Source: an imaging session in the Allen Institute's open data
# Interneurons in visual cortex signal a change that the mouse fails to report

This mouse had learned to lick whenever a flashing picture was swapped for another, and it did so well, with one exception. When one particular picture arrived, it licked on only 4 of 34 occasions. The inhibitory neurons of its primary visual cortex made no such exception. They responded as strongly to that picture's arrival as to the changes that earned water.

The same cells held a second surprise. Beneath their brief responses to each flash lay a slow calcium level that depended on which picture had been showing, and it outlasted the picture by seconds. Cells in the upper layers were the slowest to lose this trace. They were also the slowest to recover from a broad dip in activity that accompanied drinking.

## The circuit and the experiment

Cortical inhibition comes from several families of interneurons. As known from other work, parvalbumin cells track local excitation and restrain the cell bodies of pyramidal neurons. Somatostatin cells inhibit dendrites. VIP cells, commonest in the upper layers, mainly inhibit other interneurons. Layer 1 has its own inhibitory cells, which lie among long-range inputs from the rest of the brain.

Here the calcium indicator jGCaMP8s was expressed in inhibitory neurons of all families in one seven-month-old male mouse. The families cannot be told apart, so every cell-type assignment below is a guess. The recording followed 768 cells in eight planes, 32 to 375 µm deep, about 9.5 times a second. "Upper" means the 391 cells at 32–176 µm, and "deep" the 296 cells at 289–375 µm. Activity is given in units of each cell's own standard deviation (SD).

The mouse was at the last stage of training. For an hour, one of eight natural pictures flashed for 250 ms every 750 ms, with grey in between, repeating until another took its place. Five minutes of grey screen came before and after the task, and a short repeated film ended the session. The mouse reported 200 of 270 changes, with a median delay of 0.48 s, and licked falsely at 9% of repeats when it had not been licking recently. It ran for 92% of the task and slowed sharply to lick.

The basic visual responses were ordinary. Repeated flashes excited 662 cells (86%) and suppressed 11. A change raised the mean response 2.3-fold, and 521 cells responded more to a change than to a repeat of the same picture. On missed changes, the extra response was gone by the second flash. The counts are generous, because cell bodies pick up light from the surrounding mesh of inhibitory fibres, the neuropil. Subtracting that light in full, which probably overcorrects, leaves 329 excited cells and 213 that prefer changes.

## The ignored picture evokes a full change signal

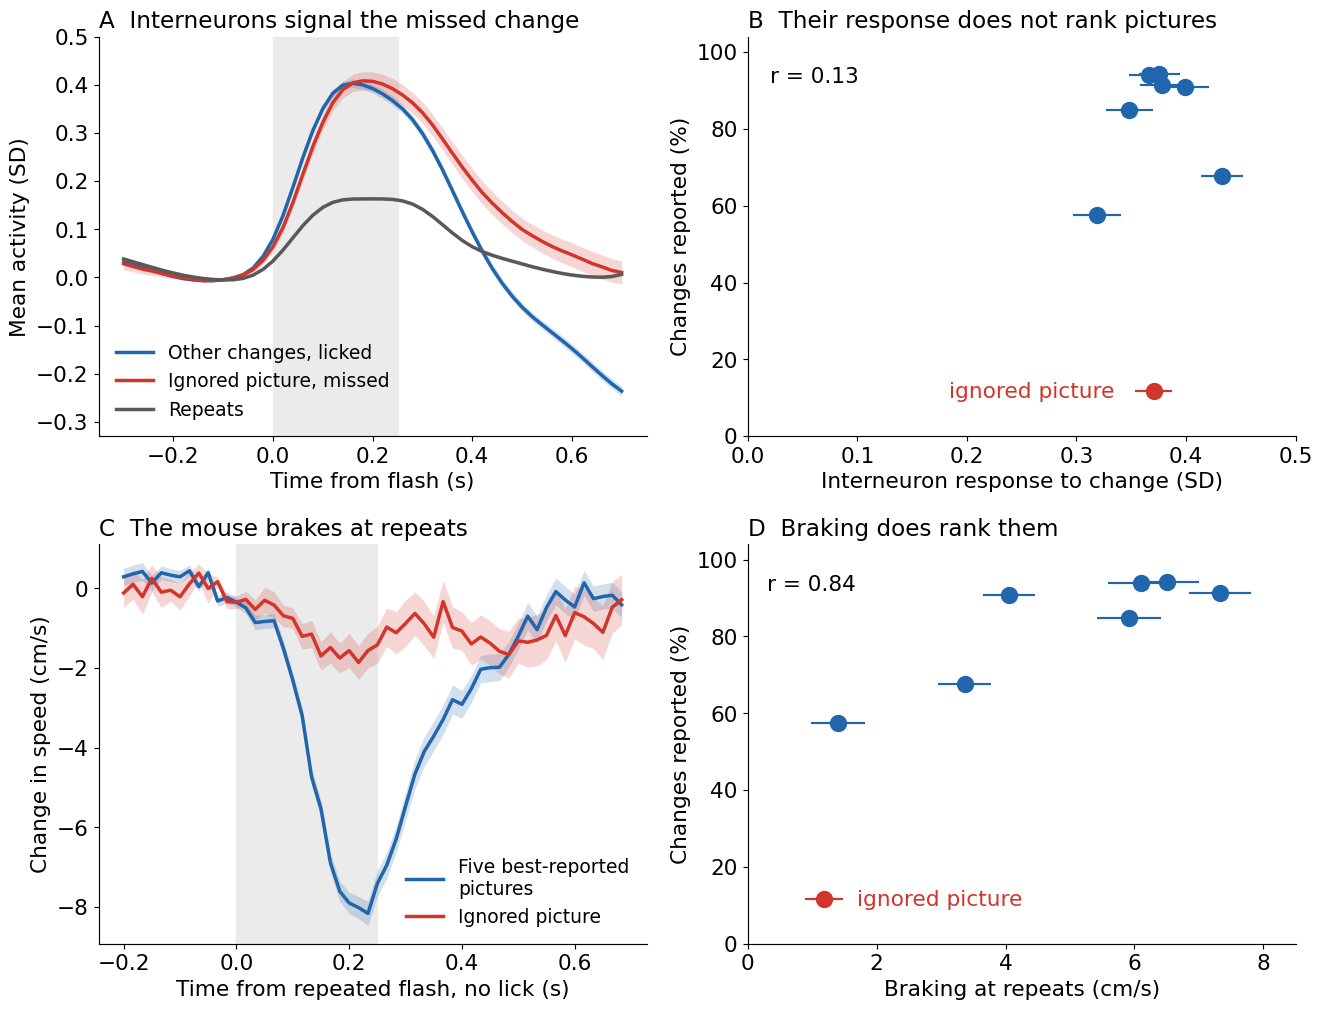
*Interneuron responses (A, B) and running (C, D) compared with the mouse's reports. Shading marks the flash, and each dot is one picture. Bands and bars are standard errors. Slow sampling blurs the onsets in A, and smoothing makes the braking in D smaller than the troughs in C.*

The mouse reported 83% of changes to the other seven pictures, but only 12% of changes to the one called "ignored" here. The failure ran in one direction: when the ignored picture was replaced, the mouse licked on 31 of 34 occasions.

The interneurons rose by 0.38 SD on the 30 missed arrivals of this picture, and by 0.39 SD on reported changes to the others. The pattern across cells was also the usual one. A readout based on the other seven pictures separated these missed changes from repeats with a score of 0.97, where 0.5 is chance and 1 is perfect. Across all eight pictures, the size of the change response bore no evident relation to how often the mouse reported it (r = 0.13).

The cells were not wholly unrelated to the decision. For a given picture, their response was 0.06 ± 0.02 SD larger on hits than on misses, about 15%. Most of that difference remained after allowing for running speed and time in the session. Fluctuations in the cortical response thus went with the outcome of single trials, yet did not explain why one picture failed.

The change signal probably arises from adaptation. Inputs driven by the repeated picture weaken, a new picture recruits fresh ones, and interneurons pool the result. A model with depressing synapses reproduces both the adaptation and part of the one-way asymmetry that mice show in this task (Hu et al., 2021, PMC8480767). In this mouse, the summed inhibitory response in this patch of cortex was not the bottleneck. The animal may have relied on another part of the visual field, on particular excitatory cells, or on a later stage that weights the pictures unequally.

## The legs rank the pictures as the licks do

Even at repeated flashes that drew no lick, the mouse briefly braked. Its speed began to fall about 0.1 s after the picture appeared and was lowest at about 0.2 s. From a running speed near 37 cm/s, it lost about 8 cm/s for the five best-reported pictures, and about 2 cm/s for the ignored one.

Braking at repeats predicted how often each picture was reported when it arrived as a change (r = 0.84 across eight pictures, p = 0.009). The relation held without the ignored picture (r = 0.87). It was not exact, since a second picture caused almost as little braking and was still reported 58% of the time. The interneurons were only loosely tied to the brake. For a given picture, a typical upward fluctuation in their response went with about 1 cm/s of extra slowing.

Even the ignored picture's arrival reached the legs. On 26 arrivals that drew no lick, not even a late one, the mouse ran about 5 cm/s slower over the next half second, against 1 cm/s after repeats of that picture (p = 0.01).

Each picture therefore seems to have its own pull on action, present whether or not it is new. One guess is that a flash starts a stop-and-lick sequence, which a change helps to carry through. Sudden light is known to halt running mice through the superior colliculus (Visser et al., 2024, PMC11290320), so the midbrain is a candidate for the fast first step. This session cannot tell an innate reflex from a learned preparation to lick.

## A slow level holds the previous picture

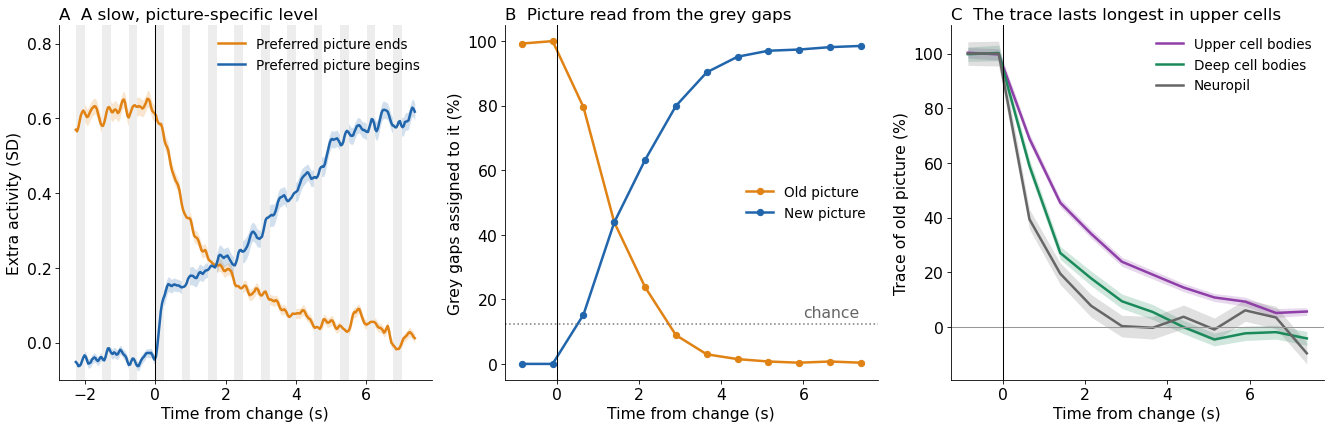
*A: the 150 most picture-selective cells, chosen on separate trials, relative to changes that did not involve their preferred picture. B: the picture identified from all cells late in each grey gap. C: the fading of the old picture's pattern.*

The average flash response was brief, falling by half about 0.1 s after the picture vanished. Yet in the last 0.2 s of the grey gap, the population still identified the repeating picture on 99% of held-out occasions, against 12.5% by chance. The level between flashes depended on the picture in 729 cells, and substantially in 249, where the picture explained over 5% of the variation left after running and licking. Pupil size and gaze, which might also differ between pictures, were not available.

This level built up and drained over several flashes. In the gap after the first flash of a new picture, the population still indicated the old picture 80% of the time and the new one only 15%. Old and new drew level at 1.4 s, and the new picture reached 90% only at 3.6 s, its build-up stalling while the mouse drank. The old trace faded at the same rate after hits and misses, so it needed neither licking nor water.

The pace depended on depth. Among the substantially selective cells, the median time constant of build-up and fading together was 3.0 s in 162 upper cells and 1.6 s in 47 deep cells. Fading alone was quicker, at about 2.3 and 1.2 s. About two seconds after a change, upper cells retained 34% of the old pattern, with little difference among their four planes, and deep cells 18%.

The slow level was also more than a scaled copy of the flash response. Within a cell, the ranking of pictures by slow level was typically unrelated to their ranking by brief response to repeats (median r = −0.07). It did partly follow the response to each picture's first flash (r = 0.37).

It is tempting to call this the memory that the task requires, but one result argues for caution. The neuropil, which contains interneurons' axons and dendrites, kept only 8% of its old pattern two seconds after a change. Persistent firing should show in axons too, although the neuropil blends many cells with different preferences and is only an indirect test. In striatal cholinergic interneurons, calcium signals are likewise known to decay more slowly in cell bodies than in neuropil (Rehani et al., 2019, PMC6338468). An economical guess is that the cell bodies accumulate calcium over seconds of picture-dependent firing, and the indicator, which itself binds calcium, may prolong the signal. They would then carry a chemical record of the recent past, which their targets may never receive.

## Interneurons dip during drinking, and upper cells recover last

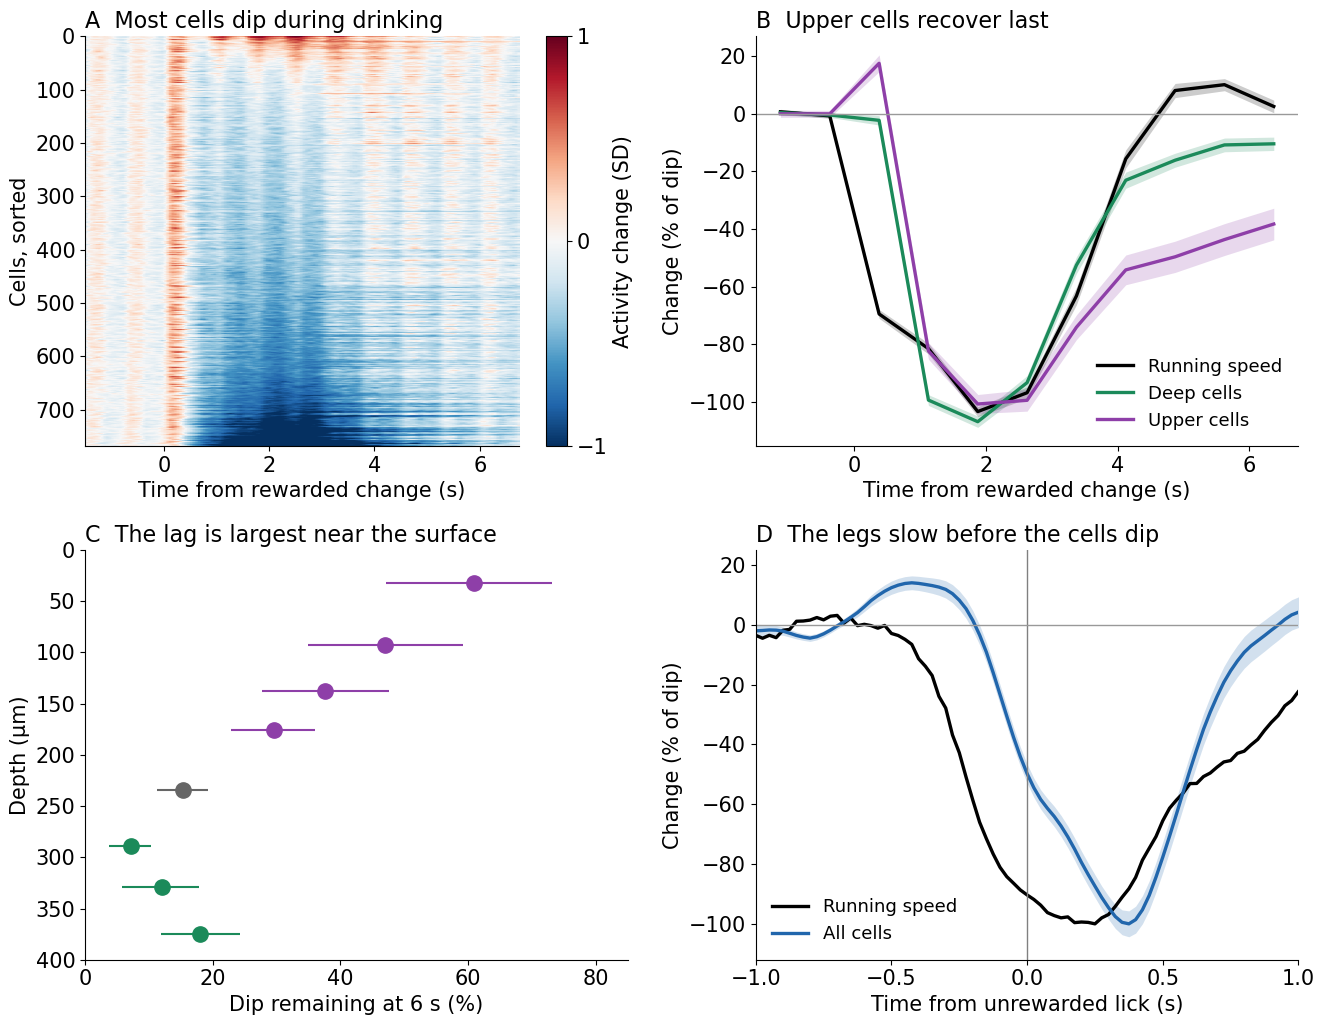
*A–C: 162 rewarded changes after which the mouse resumed running without further licks. C gives the remainder as a share of each plane's own dip, with 95% intervals. D: 187 false licks, relative to unlicked flashes of the same pictures.*

After a reported change, the mouse slowed from 37 to 8 cm/s and drank. Activity fell in 672 cells (88%), and still in 551 with the neuropil fully subtracted. The typical cell lost about a sixth of its fluorescence above background, to which shifts in blood volume or brain position could contribute. Vision continued through the dip, with flash responses reduced by about a third.

Reward has been found to activate most VIP cells across the cortex during early learning of an auditory task (Szadai et al., 2022, PMC9683790). In this trained, running mouse, a fall dominated instead. Stopping explained only part of it. In 26 unrewarded licking stops that lasted at least 1.5 s, the dip was about half as deep, though it reached three-quarters in a few of the longest. The cells' dependence on speed away from rewards predicted 56% of the drinking dip, and speed and licking together 68%. Loss of the excitatory and neuromodulatory drive that accompanies running probably supplies about half of the fall. The rest may reflect licking, swallowing or a drop in arousal once water arrives.

Six seconds after the change, the mouse was back at full speed. Deep cells had nearly recovered, with 11% of their dip remaining, but upper cells still showed 41%. The remainder ranged from 61% at 32 µm to 7% at 289 µm, and was 12–18% in the two deepest planes. All four upper planes were in fact left equally low, by 0.13–0.15 SD against 0.03–0.06 SD in the deep planes. The share was largest at the surface because the dip there was shallowest. The contrast between upper and deep cells held among the brightest cells and under full neuropil subtraction.

This resembles the depth pattern of the picture trace. Cells whose trace faded more slowly also recovered later (rank correlation 0.29), but largely because both went with depth (0.12 within a plane). The upper neuropil again ran ahead of the cell bodies, retaining only 17% of its dip. Slow calcium clearance in the interneuron types common in the upper layers could underlie both findings. A lingering neuromodulatory state may add to it. The lag had no visible cost: the mouse reported 81% of the 48 changes that came 6 to 7.5 s after a reward.

## Before a lick, the legs move first

False licks show what precedes an action when the picture has not changed. Mean activity before the flash gave no warning of them. The response to the flash that triggered a false lick was about 12% larger than usual, a faint echo of a real change.

The large event was the dip, and it came late. Running speed had completed half its fall 0.25 s before the tongue touched the spout. The interneurons reached their halfway point only at the lick itself. In the last 0.2 s before contact, about a hundred cells were below their usual level and 17 above it. A quarter of a second after the flash, running speed alone predicted a coming lick better than all 768 cells together (scores of 0.89 and 0.73).

Calcium signals lag firing, which accounts for some of this delay. Even so, the order of events suggests that the dip reports an action already under way. The population showed no clear build-up towards the decision.

## Running lifts many cells, while a small upper group rises with licking

During the task, 688 cells rose with running speed and 44 fell. The coupling was strongest at 289 µm (median r = 0.37) and weakest at 32 µm (0.14). Much of it came from the stops to drink. Away from licks and rewards, where speed also varied less, the median correlation dropped from 0.25 to 0.07, and only a third of the cells still rose with speed.

Running still mattered without the task. On the opening grey screen, 288 cells rose with speed and 10 fell, and the cells most strongly coupled there tended to be so in the task (r = 0.54). On the closing grey screen, when the mouse averaged 42 cm/s, only 124 rose and 46 fell. The drive may saturate at high speed. A broad increase fits earlier findings that running raises the activity of all three main interneuron families during visual stimulation (Pakan et al., 2016, PMC5030095).

Forty-five cells rose during drinking while their neighbours dipped. In 28 of them the rise was plain even before neuropil correction, and 23 of those lay in the top three planes, which held only 39% of all cells. Their flash responses grew by about half during drinking. They also rose after brief false licks, by half as much as during a drink, so they did not need water. They may be released from inhibition when the majority falls quiet, or driven by an input tied to licking or the expectation of reward.

## A blank screen redistributes activity

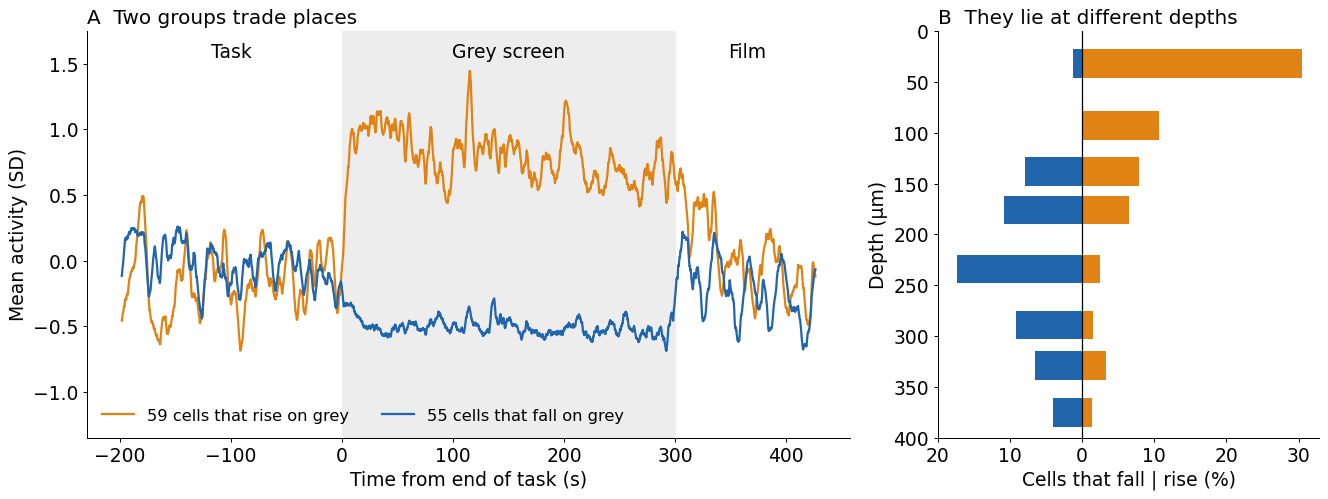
*Cells whose level shifted by more than 0.5 SD when the task ended, and their share of each plane.*

When the flashes ended, the mouse kept running. At matched speeds of 43–44 cm/s, the population mean barely moved (−0.01 SD). Beneath that steady mean, 59 cells rose by more than 0.5 SD and 55 fell by as much. At 13 comparison points within the task, typically about 20 cells shifted that far in total, and at most about 60.

The two groups lay at different depths, with medians of 93 µm for those that rose and 234 µm for those that fell. In the top plane, nominally layer 1, 25 of 82 cells rose and only one fell. The rising cells switched within seconds and stayed high for five minutes. Fifty of the 59 had also been higher on the opening grey screen than early in the task, and 49 fell again when the film began. Slow drift is therefore an unlikely explanation.

Oddly, 45 of these grey-preferring cells were excited by individual flashes, or 26 with full neuropil subtraction. A picture gave them a brief push, while a stream of pictures held them down. Fast excitation combined with slower inhibition from the visually driven cells below would produce this. VIP cells, which favour weak contrast and oppose somatostatin cells (Millman et al., 2020, PMC7591255), are candidates, as are layer 1 cells. However, VIP cells in this task are typically suppressed by each familiar picture and ramp up between flashes (Garrett et al., 2020, PMC7043888). Such suppression was rare here, in 11 cells, or 31 with full neuropil subtraction.

Most cells responded to something shown. The film drove 567 cells (74%) reliably. Only about ten cells had no detectable response timed to flashes, changes or the film, but that rose to a quarter of all cells with the neuropil fully subtracted. Even in this larger group, about three in four changed during drinking or carried a slow, picture-dependent level.

## What this session suggests

In this one mouse, interneurons combined a fast signal that something had changed, a broad drive that grew with running and fell away during drinking, and a slow calcium level set by the last few seconds. The fast signal was delivered whether or not the animal licked. The slow level lasted longest in the upper layers. Whether it reaches other neurons as sustained inhibition, or stays inside the cell bodies, would take electrical recording to decide.

